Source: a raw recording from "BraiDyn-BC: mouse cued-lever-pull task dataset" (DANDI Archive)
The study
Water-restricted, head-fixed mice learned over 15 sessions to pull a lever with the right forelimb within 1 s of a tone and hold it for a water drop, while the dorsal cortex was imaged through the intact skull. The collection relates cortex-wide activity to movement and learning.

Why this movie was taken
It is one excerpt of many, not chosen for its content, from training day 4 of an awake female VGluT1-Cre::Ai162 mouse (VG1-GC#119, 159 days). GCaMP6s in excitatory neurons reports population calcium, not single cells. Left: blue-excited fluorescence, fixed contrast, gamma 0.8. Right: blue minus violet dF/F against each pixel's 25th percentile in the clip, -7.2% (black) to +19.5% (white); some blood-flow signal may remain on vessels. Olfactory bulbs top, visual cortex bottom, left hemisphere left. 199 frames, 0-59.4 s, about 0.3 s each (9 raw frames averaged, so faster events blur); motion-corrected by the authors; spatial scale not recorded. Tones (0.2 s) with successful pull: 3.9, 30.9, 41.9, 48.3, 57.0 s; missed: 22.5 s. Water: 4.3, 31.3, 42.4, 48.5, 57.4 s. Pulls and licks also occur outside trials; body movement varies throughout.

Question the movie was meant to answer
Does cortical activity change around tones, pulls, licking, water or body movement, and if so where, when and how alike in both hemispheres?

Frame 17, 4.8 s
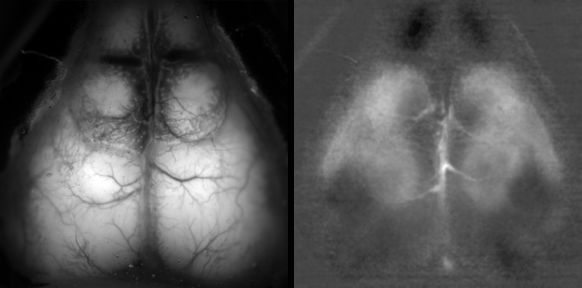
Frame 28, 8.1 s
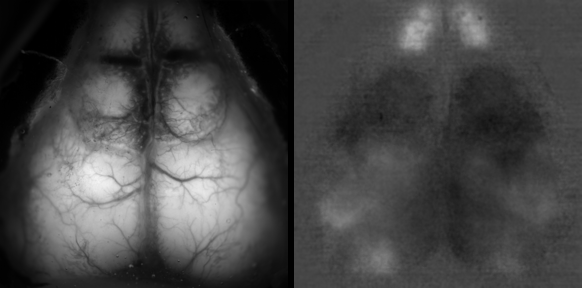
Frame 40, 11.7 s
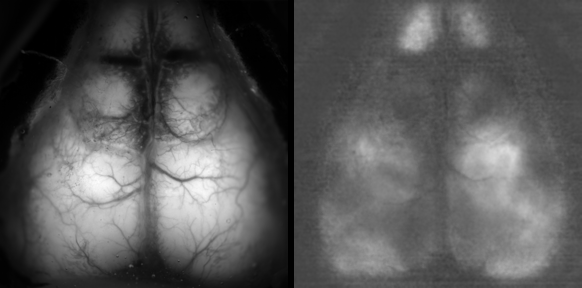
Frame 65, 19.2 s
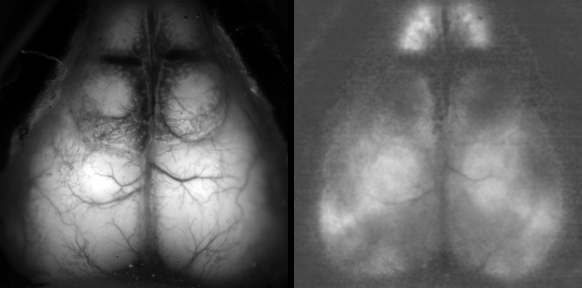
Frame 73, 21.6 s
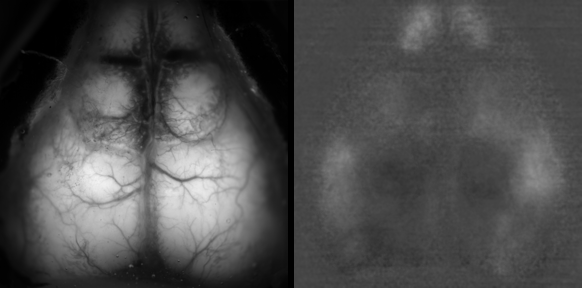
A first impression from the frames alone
A medial-retrosplenial rise marks starting an action after a pause, cued or not, and is absent when the mouse is already engaged. Seen: a triangular posterior medial area rises at 9.9, 23.7, 31.5 and 42.3 s while limb and often visual cortex are still low. Notes place its onset just before or at the pull, including uncued pulls. It is missing at 48.3 s, when the mouse is already licking, and weak at 36.3 and 57.3 s. Inference: it may report a change from rest to action, or an arousal transient, instead of the tone or pull itself. The weak cases show that a pause is not sufficient. The adjacent midline vein flashes at similar times, so blood or motion must be excluded, though the rise extends well beyond the vein.

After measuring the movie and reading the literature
Midline cortex flashes in pauses, often before action
In four mice, a midline strip of cortex usually brightened around the moment a mouse began pulling or licking after a pause (47 of 61 times), typically before the limb areas did, but similar flashes also came in pauses with no pull or lick after them (24 of 59 flashes), so this is not a dedicated start signal.

Untested first: the cause. Neither pupil, face video nor full-rate load signal was available, and the prediction of action came out weak.

The medial rise is seen. At 3.9 and 9.6 s in the main movie a bright strip on both sides of the midline, wide over probable retrosplenial cortex and reaching medial frontal cortex, stands out while limb cortex is dark. It is present in the blue channel with almost no violet change, dips on the midline, precedes the vein's own flash and survives vessel regression, as does 23.7 s. The examples at 31.2 and 42.3 s do not survive it.

It repeats in six clips from four mice. The retrosplenial rise exceeds 2.5% at 47 of 61 onsets after a pause and at 6 of 30 pulls in engagement. Retrosplenial half-rise precedes limb in 49 of 50 scorable onsets, median 0.41 s; nine more had no scorable rise. Cued and uncued onsets are similar. One clip does not beat its null (p=0.11), and the engaged comparison rests mainly on three clips.

Could processing produce it? The fixed per-pixel baseline cannot change time order, but averaging to 0.3 s limits the lead to about one frame, limb cortex sits near the display floor, and its slow decay and longer rise delay its half-height. The lead may therefore be overstated. The unclipped left panel shows the same order at 3.9 s, and the retrosplenial signal is up while limb is still down in the frame before onset. Clips are single minutes from long sessions, so rates may not generalise. Subtracting violet leaves some vessel signal.

As a marker of starting to act it is only partly supported. Adjusting for baseline halves the effect (t=2.9). Of 59 medial-only events, 24 have no lever or lick link, as at 29.7 s, and only 29 of 61 onsets are caught. In quiet, 31 of 53 precede action within a second, 23.5 expected. An earlier map-matching test was at chance in five of six clips. Six of 24 tones coincide with an event, including one missed tone without action, so a tone share is not excluded. The highest retrosplenial value in the main clip, at 53.7 s, comes during licking within a cortex-wide rise.

I favour a quiet-state transient, from partial arousal or covert movement, that often precedes action; this meaning is inferred. Nearest known: PMC12871110 reports a parietal-retrosplenial motif before spontaneous paw movement. Left as new are the lead over limb cortex and the contrast with engaged pulls, in four mice, after a limited search.

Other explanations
1. Premotor signal specific to leaving rest (first reader's preferred reading), about 12%. For: lead over limb, cue independence, rest term +1.7% (t=2.9) with limb and RSC baseline in the model. Against: 24 of 59 events without action, 32 of 61 onsets missed by the medial-only rule, near-chance prediction, pause length unrelated (rho 0.19, p=0.14).
2. Baseline and indicator-shape effect only, about 14%. For: rise correlates -0.63 with RSC baseline; adjustment halves the rest effect. Limb signal is still decaying after earlier action, rises longer, and sits near the display floor (-7.2%), so its half-rise is late and an early start could be hidden. Against: in the frame before onset RSC is +1.3 and limb -2.6 relative to base (n=60); the whole spatial pattern differs; the left panel, not clipped low there, also shows RSC up while limb is down at 3.9 s (plot).
3. Blood flow or image motion as the main cause, about 5%. For: 31.2 and 42.3 s vanish after vein and violet regression. Against: frames 14, 33 and 80 survive; shifts tiny. The regression was run in the main clip only.
4. Tone response, about 4%. For: the medial rule fires within -0.3 to +0.7 s of 6 of 24 tones, including one missed tone of two (rec_16130929, 11.2 s, no lever or lick), which is the refuting case the first reader named, though its detection frame starts 0.1 s before the tone. Against: 44 uncued onsets, no rise at the main clip's missed tone, rise before the tone at 3.9 s.
Movement starting before the sensors register it is a version of the best explanation, not separated from arousal by anything here.

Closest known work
Nearest: PMC12871110 (passages opened), wide-field imaging of spontaneous forepaw movement in mice: a parietal-retrosplenial motif is preferentially active 1 s before movement; other motifs are local retrosplenial bursts. Same: retrosplenial activity before uncued forelimb movement. Left as new here: the medial rise while limb cortex is low, its lead over limb cortex, the contrast with pulls in engagement, and similar size for cued and uncued onsets; not found in the passages read.
PMC9671502 (opened): self-initiated lever pulls; average motor, limb and retrosplenial signal falls from as early as -5 s before rewarded pulls; motor and limb rise about 2 s before isolated paw movements. Same: falling limb signal before pulls. Differs: no brief medial transient in the passages read; its limb rise before paw movement differs from the order seen here.
PMC10120783 (opened): widespread activation at spontaneous locomotion start, marginal decrease before it; retrosplenial connectivity rises only with visual nodes.
PMC13326863 (opened): twitch and whisk events in stationary mice followed by pupil dilation; auditory cortex only.
PMC11136495 (opened): whisking-related group denser in retrosplenial and other areas; one preliminary session.
PMC13313688 (opened): RSC first to discriminate context in a whisker task; stimulus-driven.
PMC7142160 (abstract only): association areas including retrosplenial suppressed early in trials before learning threshold.

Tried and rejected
Matching to the average rest-onset map, leave-one-mouse-out: onsets were caught no better than chance in 5 of 6 clips (p 0.06-0.64; rec_16131036 p=0.002). The score was dominated by limb cortex fading after earlier action and it missed visible cases, so I replaced it, but as run it is a negative result. Its replacement was designed afterwards; it finds 3.6 and 9.3 s but misses 23.8 s, a visible case, and is significant in 4 of 6 clips. Plain RSC peaks: 46 of 66 overlap action, which covers 51-65% of the time, so they are not specific. Pause length does not predict the rise (rho 0.19, p=0.14). Load sensor uninformative. Event totals differ by one (59, 60) because checks merge frames differently. The search allowance ran out.

